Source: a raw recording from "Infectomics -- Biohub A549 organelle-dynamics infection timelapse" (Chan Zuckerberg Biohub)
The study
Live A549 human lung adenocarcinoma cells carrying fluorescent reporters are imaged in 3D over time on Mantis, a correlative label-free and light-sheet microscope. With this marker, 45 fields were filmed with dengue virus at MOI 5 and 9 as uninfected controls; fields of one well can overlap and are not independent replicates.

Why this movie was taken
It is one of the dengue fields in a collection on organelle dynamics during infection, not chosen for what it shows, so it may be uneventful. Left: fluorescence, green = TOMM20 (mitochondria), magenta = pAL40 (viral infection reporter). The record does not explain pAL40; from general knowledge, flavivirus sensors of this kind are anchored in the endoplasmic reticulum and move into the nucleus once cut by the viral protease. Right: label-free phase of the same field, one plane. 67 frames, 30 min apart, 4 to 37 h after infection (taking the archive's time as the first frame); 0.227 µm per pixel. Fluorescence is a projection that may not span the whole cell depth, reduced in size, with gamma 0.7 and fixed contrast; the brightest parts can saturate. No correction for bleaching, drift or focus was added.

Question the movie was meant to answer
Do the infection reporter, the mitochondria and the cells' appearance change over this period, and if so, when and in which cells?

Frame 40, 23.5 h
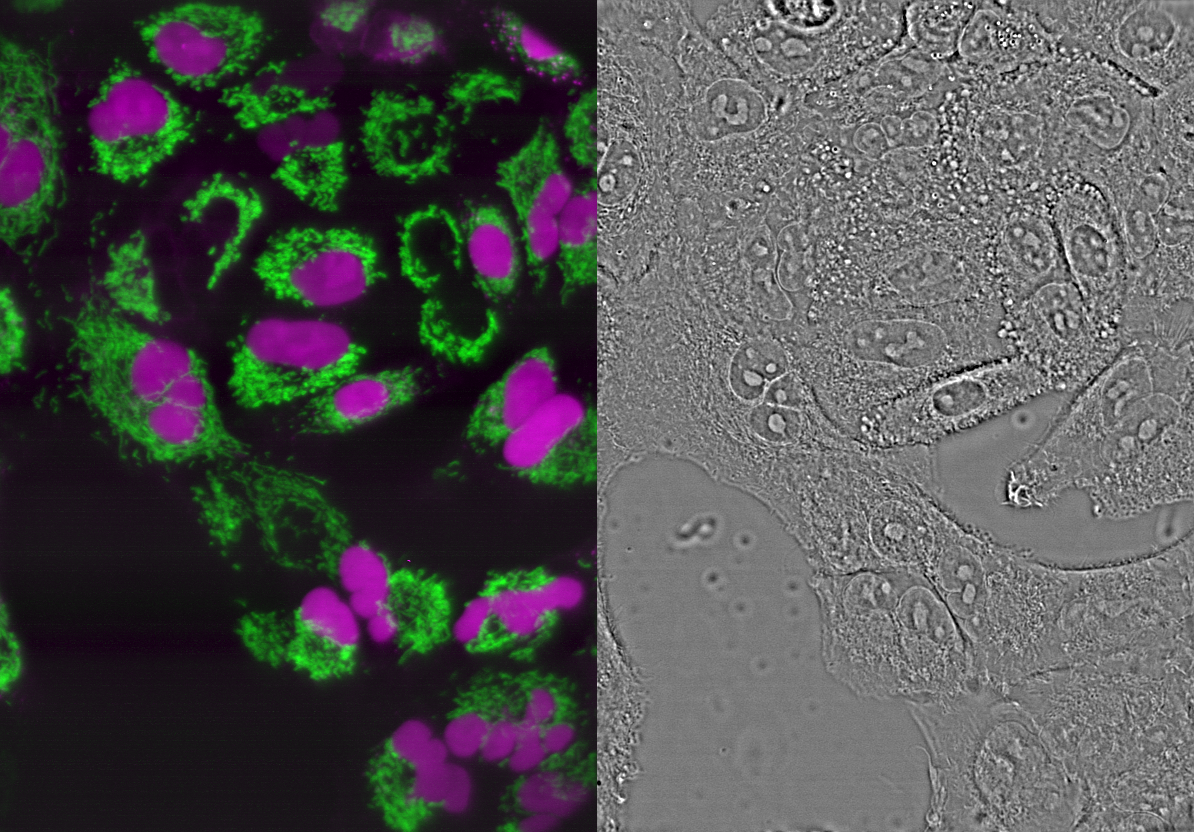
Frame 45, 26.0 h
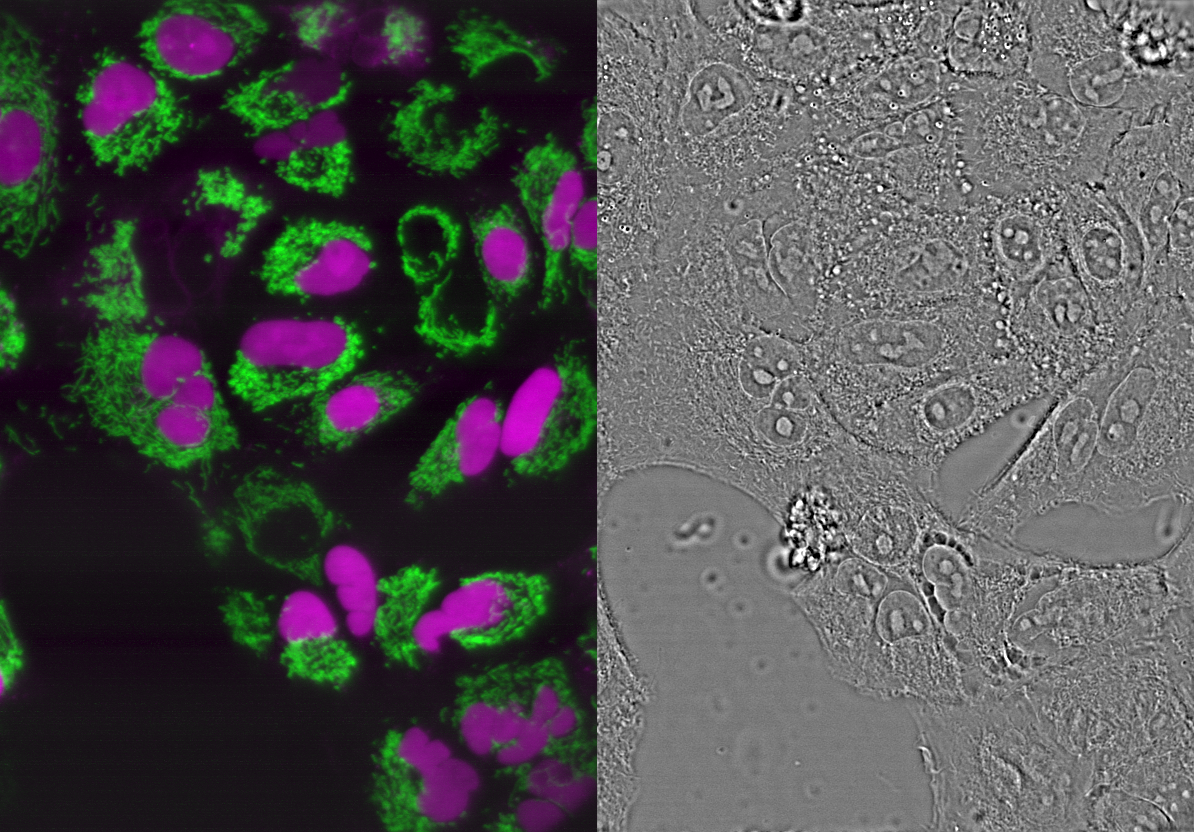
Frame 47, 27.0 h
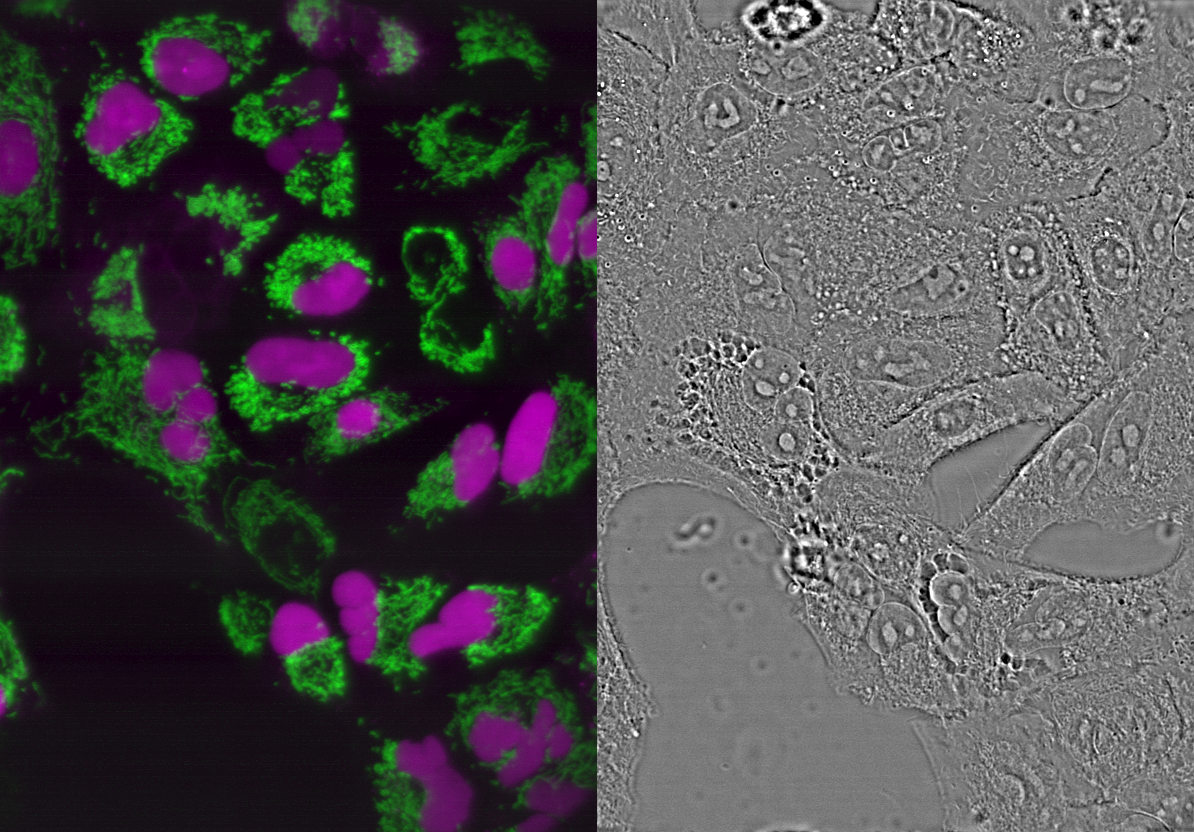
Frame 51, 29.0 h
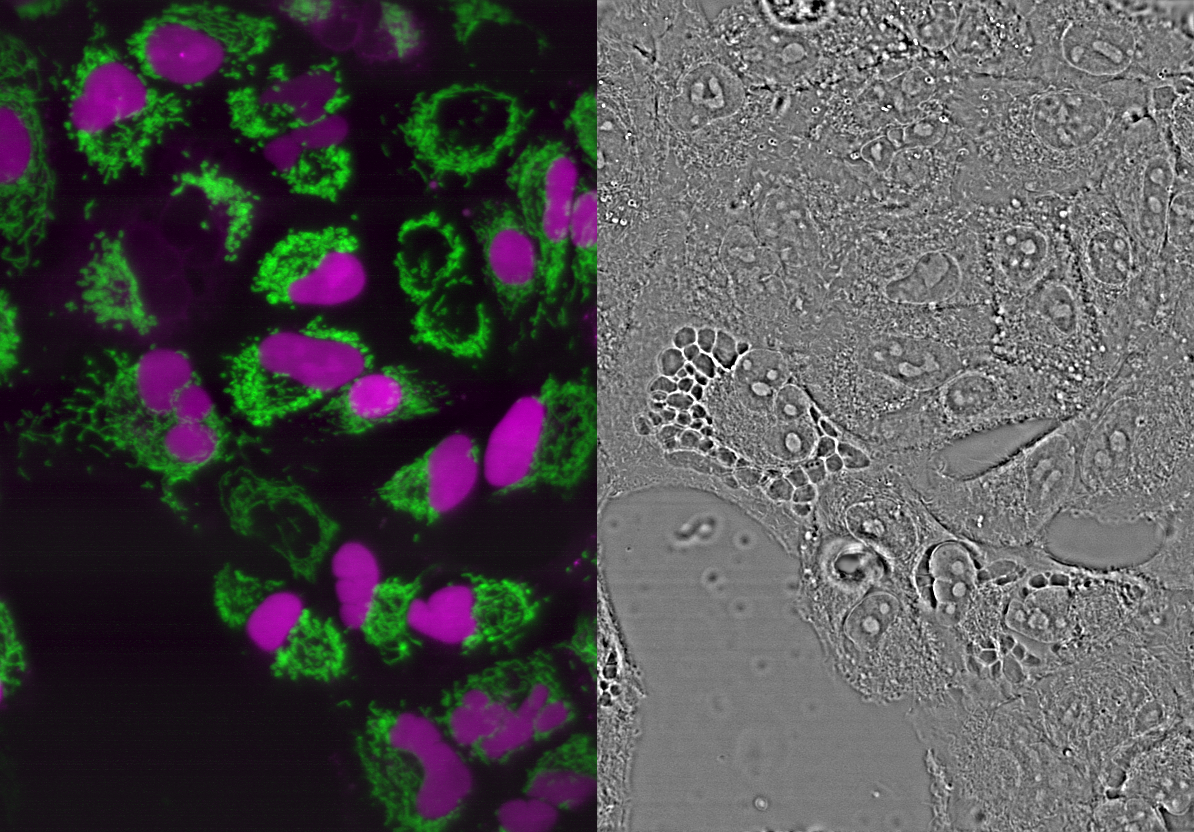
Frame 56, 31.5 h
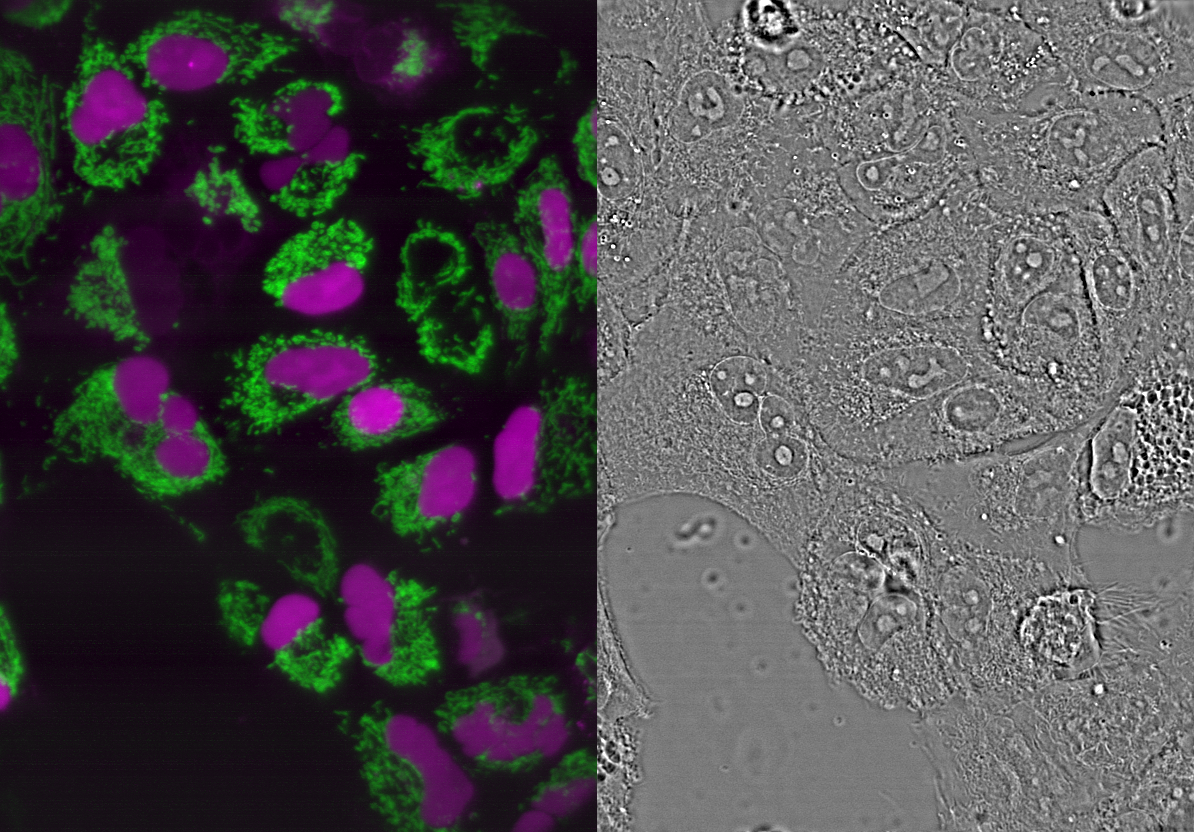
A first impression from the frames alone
Honeycomb vacuolation that fills living reporter-positive cells and then clears within about four hours. Seen: the trinucleate cell's smooth cytoplasm gains small vacuoles at 26.5 h, a packed honeycomb by 28.5-29 h, a few clusters at 30 h and none by 31 h. Nuclear pAL40 and TOMM20 tubules persist throughout. The lower-group sister follows nearly the same time course, and the right-hand cell across the gap does so later (31-33 h). Established: Zika, a related flavivirus, vacuolates human cells, and swollen macropinosomes or endosomes can be resorbed. Inference: full recovery fits a resorbable endosomal or macropinosomal compartment, or relaxing ER, better than a terminal death programme. A reversible foam that individual infected cells survive is not explained by the background.

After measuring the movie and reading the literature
Some infected cells fill with vacuoles, then recover
In dengue-exposed lung cells, large clear bubbles can pack the cytoplasm for a few hours and then vanish while the cell lives on (5 of 12 such cells followed), but other cells with the same bubbles die or keep them.

What cannot be tested here comes first: there is one phase plane, no compartment marker, and no blinded every-frame count in controls. Cause and membrane of origin are open.

What is seen is that some A549 cells in dengue-infected wells fill with clear, polygonal vacuoles and then empty again. In a trinucleate cell with reporter-positive nuclei, small vacuoles appear at 26.5 h, reach about 4-6 µm by 28-29 h and are gone at 30.5 h. Phase texture in that zone rises about fourfold and falls to near baseline; it later creeps up again without visible vacuoles. The middle sister of the lower group does the same from 25.5 to about 30 h, and a cell across the gap from 30 to 33 h.

The first reading left out the failures. In the main movie 4 of 7 vacuolated cells cleared, one died, one probably died and one was still vacuolated at the end. Over all movies 5 of 12 followed cells cleared and lived on. Cells were picked by eye, so this is not a rate.

Focus does not explain it: fixed debris keeps constant contrast and nucleoli stay sharp. The fluorescence projection cannot produce vacuoles in the separate phase panel; it supports them, with mitochondria excluded from the segmented vacuoles more strongly than from shifted masks, though only few compartments were segmented and refilling is partial. A single phase plane could in principle hide residual vacuoles at other depths.

Honeycomb cells recur in all three other dengue wells opened and were not seen in two uninfected fields of one well, at sampled frames. In B2, vacuole walls disappear, leaving one lucent area that shrinks while nucleus and mitochondria remain; a gap between cells is a rival there. Reporter was matched in 6 of 12 cells and was nuclear in all, but most cells in these fields are positive, so no association is shown.

Recovery does not favour endosomes over ER, as the first reader argued, since dilated ER might also relax. Debris appears beside the lower group in the frame when its sister starts to vacuolate, so a response to dying cells is a live rival.

The nearest paper opened shows BK polyomavirus making endo-lysosomal vacuoles that vanish without apparent harm. Zika vacuoles are described as ER-derived and ending in paraptosis-like death (a review). What remains new is recovery of individual cells within hours in a dengue infection, not found in these searches. Dextran and ER-lumen markers through one episode, and blinded counts over all 45 dengue and 9 control fields, would decide.

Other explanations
1. Vacuoles leave the phase plane. Against: nucleoli and fixed debris stay sharp, and texture falls in one cell while it rises in another. One plane only, so not excluded. 0.04.
2. Ordinary A549 or phototoxic vacuolation. Against: not seen in two uninfected fields. For: one control well, control frames 3-8 apart against episodes of about 6-9 frames, so short ones could be missed. 0.25.
3. Paraptosis-like death as in Zika. For: 2 of 12 cells die or probably die. Against as a full account: 5 of 12 clear and survive. ER origin is not excluded by recovery, so the first reader's preference for endosomes is not supported.
4. Bystander response to material from lysed cells. For: debris appears at frame 44, when the sister starts, and the trinucleate follows at 46. Against: the gap cell begins at 53, before the nearest seen death at 56. No statistics. 0.3, compatible with infection dependence.
5. Gaps from cell retraction. Possible for the large lucent area in B2, whose closure is then no vacuole recovery and would reduce the count to 4 of 12; poor fit to the many polygons inside the trinucleate cell. 0.05 overall.

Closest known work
Nearest opened: PMC11581322 (passages read): BK polyomavirus in kidney epithelial cells, transient vacuolation without apparent harm, dextran/Rab5/Rab7/LAMP1-positive endo-lysosomes, late wave beside lysed cells. Same: reversible, survivable, virus-linked. Differs: DNA virus, massive dose, most early vacuoles gone before 36 h. Left as new: the same sequence in single dengue-infected cells within hours.
PMC6971992 (passages read): review citing Monel 2017 (EMBO J, not found in the search of a check, not opened): Zika gives ER-derived vacuoles and paraptosis-like death; no recovery in the passages read.
PMC9555206 (passages read): Zika vacuoles in neural progenitors, called paraptosis; no recovery in the passages read.
PMC9640912 (passages read): live dengue ER/protease reporter in U2OS, nuclear signal from about 8 h and ER expansion over 20-24 h; no vacuole passage returned, and it ends before the times seen here.
PMC8121593 (abstract only): dengue exposure vacuolates monocytic cells.
PMC9267113 (abstract only): drug-induced methuosis in A549.

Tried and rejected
A first detector returned zero everywhere, including obvious vacuoles. A second found only 2 points in the trinucleate cell at peak, fired on bright granules and debris, and gave up to 6 hits in an uninfected field; neither is used as evidence of presence or absence. Closed-vacuole segmentation gave only 8 at frame 51, so sizes and the mitochondrial exclusion are indicative. Control comparison therefore rests on unblinded eye scoring of sampled frames. The other listed movies, two of them uninfected, were beyond the five-movie limit. The debris link was not tested statistically.

